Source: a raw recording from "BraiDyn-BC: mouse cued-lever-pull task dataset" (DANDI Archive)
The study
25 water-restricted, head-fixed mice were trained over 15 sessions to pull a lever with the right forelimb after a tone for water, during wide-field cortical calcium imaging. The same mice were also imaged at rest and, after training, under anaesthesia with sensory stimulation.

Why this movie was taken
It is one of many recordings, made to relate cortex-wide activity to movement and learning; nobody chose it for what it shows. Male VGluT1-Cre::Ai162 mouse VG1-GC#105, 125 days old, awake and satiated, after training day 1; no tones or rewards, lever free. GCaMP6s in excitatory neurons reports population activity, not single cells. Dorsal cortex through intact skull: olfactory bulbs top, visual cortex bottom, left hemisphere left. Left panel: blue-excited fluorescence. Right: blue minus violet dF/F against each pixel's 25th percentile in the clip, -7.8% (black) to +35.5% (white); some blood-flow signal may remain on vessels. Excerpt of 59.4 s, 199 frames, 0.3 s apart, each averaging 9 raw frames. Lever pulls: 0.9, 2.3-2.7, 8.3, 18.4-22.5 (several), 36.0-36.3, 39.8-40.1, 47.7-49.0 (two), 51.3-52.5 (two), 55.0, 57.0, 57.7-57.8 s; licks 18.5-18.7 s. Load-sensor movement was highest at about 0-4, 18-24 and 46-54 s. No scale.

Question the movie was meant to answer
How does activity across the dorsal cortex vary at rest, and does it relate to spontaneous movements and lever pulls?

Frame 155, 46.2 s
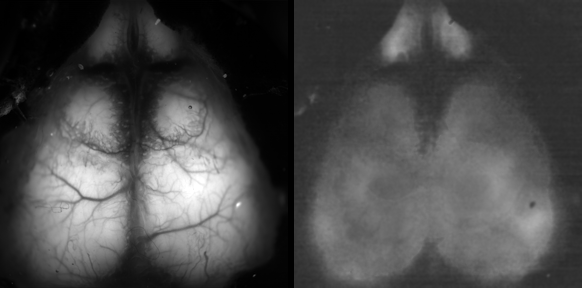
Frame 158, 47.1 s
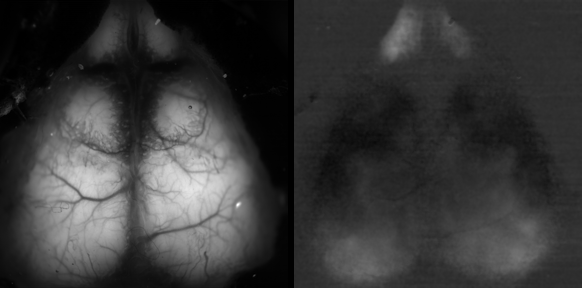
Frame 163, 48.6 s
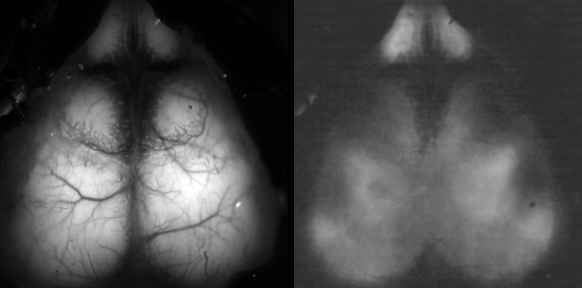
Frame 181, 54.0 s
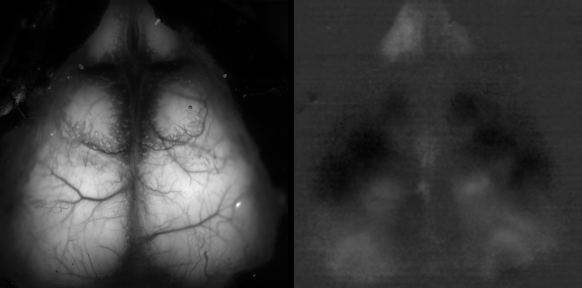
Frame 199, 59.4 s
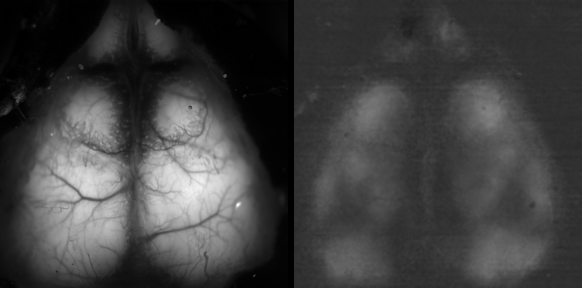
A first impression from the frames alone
One medial somatosensory site switches from a hole in the active territory to an isolated hot spot within about 10 s. At 46.2 s (surge onset) and 48.6 s the left medial somatosensory site is a dim oval inside active cortex, and a similar oval is hinted at 0.9 s. It fills when the patches peak. At 54.0-54.3 s it and its right partner are the only raised somatosensory remnants, although the surrounding cortex is in a trough. At 55.8 s the left site stands alone, and at 57.6 s it leads the right. The oval and the hot spot appear to share the same place in the close-ups. Inference: this is one body-part module, perhaps hindlimb or trunk, recruited later and released later than its neighbours. Body bracing or weight support during pulling could drive it. The notes describe the dim centre and the late focus separately and do not link them.

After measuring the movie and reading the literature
One touch-map spot dims, then brightens, independently
In one mouse, a small patch of the body-touch area, possibly the hindlimb zone, was dimmer than its surroundings at three of nine bursts of brain activity and brighter at three others, but it did not start or stop measurably later than its neighbours.

Limits first. No hindlimb map, body video, raw violet channel or 30 Hz traces could be used, so the body part and the cause are untested. The proposed cause, a module switched on and off later than its neighbours, came out against.

The observation is real. In medial somatosensory cortex, just anterior to a forked vein on the left, a small patch is dimmer than its ring by 1.9-2.8 points at 0.9, 46.2 and 48.6 s and brighter by up to 5.0 points at 55.5 s. Quiet frame noise is about 0.4. Dim and bright shapes share one place (half-depth overlap 0.42-0.81). Of 611 control positions only 6 pass the same rule, all on this site, though the rule was set after seeing it. Motion is at most 0.14 px, and the sign change survives four baselines, gain removal and rings taken only anterior or only posterior. The estimated violet change is small or opposite. Averaging and excerpting cannot easily create it: nine-frame averaging blurs timing, not place. Averaging could hide lags under 0.3 s, and the one-minute excerpt gives few bouts.

Several measurements cut against the first reading. Over nine rises the patch is dim at three, bright at three and neutral at three. Best lag is zero frames at 12 of 12 sites in six movies. Falls are slightly early, not late. The dim pattern precedes the 46 s surge. The 55.8 s spot follows a joint jump of patch and ring at the 55.0 s pull, so only 53.7-54.9 s is a remnant. The left difference ignores the load sensor (r -0.05). The right mirror has no clear hole. No clean hole was seen in any of five other movies.

What remains is a somatotopic module riding on a shared movement signal (r 0.985) with slower variation of its own. A medial component was found in 6-8 of 8 ICA runs in every movie, a mirrored one in 3-8; the search was lenient. Relative brightening above 2 points occurs in all five other movies, so brightening is common and the dim phase is what is unusual here. Hindlimb or trunk identity is inferred from position only; the dataset stimulated vision, whiskers and hearing.

The source-paper passages read do not describe this. The nearest paper opened, PMC5328594, already treats hindlimb, forelimb and trunk S1 as separate regions in spontaneous GCaMP maps. What is left as new is one patch, on one side, in one clip of one mouse, changing sign against its surround: a minor case of a known kind.

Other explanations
1) Recruited later and released later (first reader). For: dim at 3 of 9 rises; a true remnant only at 53.7-54.9 s; one extreme rise lag of 1.37 s at 35.7 s, where, however, the site was brighter than the ring throughout. Against: best lag 0 frames at 12 of 12 sites (left and right, 6 movies). Mean half-fall lags -0.06, -0.03, -0.02 s (slightly early, not late); difference unrelated to ring slope (r -0.14, 0.12, -0.07). Mean half-rise lags +0.17, +0.06, -0.10 s, unreliable because of outliers and failed fits. Lags well under 0.3 s cannot be seen. Likelihood 0.05.

2) Vein or blood-flow artefact. For: the hot spot's lower edge follows the forked vein. Against: little or opposite violet change, estimated from panels; raw and corrected differences correlate 0.97; anterior-only ring, away from the vein, gives the same signs. Likelihood 0.05; shaping of the edge is likely.

3) Baseline choice. Changing the percentile shifts values by up to about 1.3 points but not the sign at the left site's key frames; it does alter the right site. Likelihood 0.03.

4) Motion, saturation, display. Motion at most 0.14 px; no saturated site pixels in the right panel. Likelihood 0.02.

5) Right-limb use or posture tied to particular pulls, giving the left bias at 55-58 s. For: pulls at 55.0, 57.0, 57.7 s. Against: other pulls show dimming or nothing. Untested; about 0.25 as a contributing cause.

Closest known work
Nearest: PMC5328594 (opened, searched passages). Wide-field GCaMP in mice with hindlimb, forelimb and trunk S1 as separate named regions, maps seeded in hindlimb S1, and limb stimulation to confirm areas. Same: separable somatotopic modules in spontaneous activity. Left as new here: one module going from below to above its surround within one clip, in one mouse, on one side.

PMC6814845 (opened, searched passages): hindlimb stimulation evokes contralateral S1 then the mirror site; voltage dye. Same: mirrored hindlimb module. Differs: evoked.

PMC7179949 (opened, one passage): left lower-limb and right upper-limb S1 regions, mixed in one SVD component, separated into local components. Same: limb modules demixed. Differs: a method.

PMC9671502 (opened, searched passages): self-initiated lever pulls; somatosensory-limb cortex generally most informative of coming pulls. Differs: decoding, no local hole or hot spot.

PMC8514445 (opened, searched passages): resting cortical motifs aligned to an atlas. Similar only in kind.

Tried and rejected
Lag (cross-correlation, half-rise, half-fall, slope): rejected down to the 0.3 s frame. Load sensor for the left site: r -0.05. Pull-locked sign: inconsistent. Motion, baseline, gain and ring-side artefacts: rejected for the left site. Not run: raw violet channel and 30 Hz traces (absent from the files; violet was estimated from the panels), body-part overlay (no hindlimb map exists), body video. My first draft counted components by eye in 5 of 6 movies; replaced by counted ICA runs. First script failed on a missing module.

